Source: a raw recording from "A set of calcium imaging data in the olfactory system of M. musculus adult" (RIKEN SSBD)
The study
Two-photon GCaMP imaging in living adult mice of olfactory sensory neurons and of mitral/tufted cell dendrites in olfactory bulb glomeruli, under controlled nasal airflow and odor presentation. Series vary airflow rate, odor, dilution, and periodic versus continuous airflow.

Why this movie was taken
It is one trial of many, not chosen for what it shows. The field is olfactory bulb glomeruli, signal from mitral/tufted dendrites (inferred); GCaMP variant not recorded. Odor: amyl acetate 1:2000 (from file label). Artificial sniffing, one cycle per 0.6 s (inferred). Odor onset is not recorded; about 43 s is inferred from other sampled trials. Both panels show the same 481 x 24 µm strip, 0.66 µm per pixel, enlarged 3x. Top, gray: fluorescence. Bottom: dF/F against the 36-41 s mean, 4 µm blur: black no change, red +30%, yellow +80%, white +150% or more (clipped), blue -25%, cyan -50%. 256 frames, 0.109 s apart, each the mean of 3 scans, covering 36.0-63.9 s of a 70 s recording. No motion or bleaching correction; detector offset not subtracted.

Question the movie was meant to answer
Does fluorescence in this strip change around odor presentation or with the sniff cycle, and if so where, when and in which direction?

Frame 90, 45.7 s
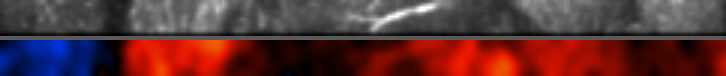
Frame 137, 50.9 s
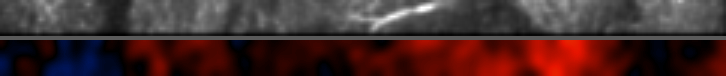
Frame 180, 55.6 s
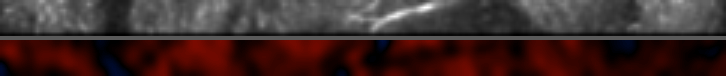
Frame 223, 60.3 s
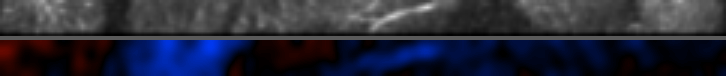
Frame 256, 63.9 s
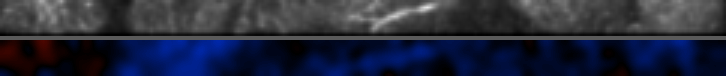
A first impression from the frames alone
Strongly excited glomerulus flips into long, local suppression with a weakened sniff rhythm after the odor. Seen: after peaking near 37%, these dendrites fall below their pre-odor mean from 56.4 s and sit 15-19% below it after 58.3 s. At 63.9 s they are still clearly low, within sharp borders. Their rhythm is 2-3% either side, against about 6% before the odor. Neuropil beyond the bright process was also strongly excited, and for longer, but ends only about 4% low, so suppression does not simply scale with prior excitation. Inference: a glomerulus-specific after-effect, such as reduced sensory-neuron excitability, presynaptic GABA-B/D2 inhibition or mitral/tufted after-hyperpolarization, removes airflow-driven activity. Calcium can fall this far only if resting activity was substantial. A local focus change is the main alternative.

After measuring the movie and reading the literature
Odor-excited glomerulus falls below baseline after the odor
In one recording, a mouse olfactory-bulb unit that had been strongly excited by a smell then dropped below its starting calcium level for at least five seconds, with its sniff rhythm about halved, while units around it kept their rhythm.

What cannot be settled comes first: there is one trial, no blank, no reference channel, no axon imaging and no other movie, so cause and repeatability are untested.

In that trial, one glomerulus strongly excited by amyl acetate ends below its starting level. Its linearised signal peaks at +57%, adapts to about +7% by 51-55 s, falls to -24% by 58.3-60 s and is still -20% at 62-64 s. The colour panel gives -14 to -16%; the gap reflects an unknown black level. Pre-odor cycles vary with an SD of 1.9%, so the fall is far outside noise.

Its sniff rhythm, relative to its own mean, falls from 8.9 to 4.6%, while three other regions keep theirs. The halving survives any plausible detector offset. Across 24 blocks of the strip, 8 fall more than 10%; of 17 blocks with a clear rhythm, only the 3 lying in this glomerulus lose over 35% of it. Airflow therefore continued, and uniform dimming is a poor explanation. Drift is negligible and texture is kept. Local focus change remains unlikely but not excluded.

Several measurements complicate the first reader's account. The bright process falls nearly as far (-21 to -15%) while keeping 80-85% of its relative rhythm, so the low is not unique to one glomerulus. Right-hand neuropil was excited more and ends only 3-7% low. The left glomerulus has an equal rhythm and no post-odor fall. And the rhythm is not simply tied to the mean: it is already lower at 51.6-56.4 s with the mean near or above baseline, reaches its minimum at 60 s, and is partly back at 62.4 s while the mean remains -20%. Indicator nonlinearity may add to the rhythm loss but does not explain its early start.

I infer reduced excitatory drive after adaptation as the leading cause, at about 40%; after-hyperpolarization, recurrent or lateral inhibition are live rivals. Suppressed mitral/tufted calcium usually comes with reduced glutamate, and long odors depress the periphery.

The nearest opened paper, PMC8474650, reports glomeruli that switch to suppression and 2 of 500 with off-activity followed by suppression. What may be left as new is the post-odor loss of clean-air rhythm in one glomerulus. The source paper was not reachable and may show it. I score this as a new case of a known kind.

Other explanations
1. Mitral/tufted after-hyperpolarization or long recurrent inhibition. For: follows excitation, P shows it too. Against: must outlast 5 s; D barely shows it. 25%; not separable from input loss here.
2. Lateral inhibition from late-active units. For: C and F show off-responses around 55-58 s as B falls. Against: both are back within about 2% by 58.3-60 s while B stays low. 15%.
3. Indicator nonlinearity: at lower calcium the same transient gives a smaller signal, so part of the rhythm loss may follow from the drop. Against: rhythm was already reduced at near-baseline mean, and P falls as far with less loss. It could contribute to the rhythm loss but cannot make the drop; not excluded.
4. Local focus change. For: a bright spot appears near x 632 at 55.9 s; no reference channel. Against: C, lying between B and P, does not fall; texture and position kept; rhythm ratio falls. 6%.
5. Vascular dimming: scales mean and rhythm together; disfavoured for B, possible for P. 5%.
6. Shifted baseline from an earlier stimulus or drift: B is flat at 36-43 s; earlier frames are not in the file. 5%.
7. Bleaching: stable neighbours and a started recovery. 1%.
The remainder after these and the 40% for reduced drive is unassigned.

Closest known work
PMC8474650 (opened), nearest: two-photon mitral/tufted glomeruli; of 500 measurements 28 on-and-off, 18 slow increase then suppression on later pulses, 2 off-activity followed by suppression, 9 suppressed. Same: glomerulus-specific suppression and polarity change in mitral/tufted output. Differs: the passages read do not describe excitation followed by a post-odor low with sniff-rhythm loss under artificial airflow. That rhythm loss is what is left as possibly new.
PMC8059884 (opened): biphasic glutamate signals in 26 of 748 glomerulus-odor pairs; suppressive mitral/tufted calcium responses nearly always come with reduced glutamate. Its suppression window ends 0.5 s after offset.
PMC4585128 (opened): after a 30 s odor, odor responses fall but nerve-stimulation responses do not, pointing to the periphery; tests re-presented odor, not clean-air signal.
PMC6597857 (opened): artificial inhalation; suppression is visible only with baseline activity; clean-air responses in 22 of 231 superficial tufted cells.
Also opened, less close: PMC6397952 (concentration-change cells), PMC11908152 (suppression during odor), PMC3610170 (adaptation and sniffing), PMC7335155 (receptor antagonism). Only passages were read in each.
PMC4463813 (search hit only): mitral after-hyperpolarization.

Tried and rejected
Rejected: strip-wide dimming, bleaching, lateral drift, repeated frames, saturation in B. Disfavoured: uniform dimming of B (rhythm ratio 0.46-0.51 with any offset tried) and blur (fine and coarse texture shrink alike).
Went against my reading: the drop does not scale with excitation (D), nor simply with pre-odor rhythm (A has it and does not fall; the correlation of -0.68 holds only after excluding A, and blocks are not independent). 5 of 12 excited blocks do not fall over 10%. P loses 15-20% of relative rhythm, so 'drop without rhythm loss' is only relative.
Faulty: my colour decode of orange pixels; positive colour values from a check not used. One search refused, quota spent.
Averaging: each frame averages 3 scans and a sniff spans about 5.5 frames, which lowers fast amplitudes but equally before and after. The dF/F baseline is only 5 s; the excerpt stops at 63.9 s of 70 s, so full recovery is unseen. Blur lowers percentages in the colour panel; the unknown black level may raise them in gray.

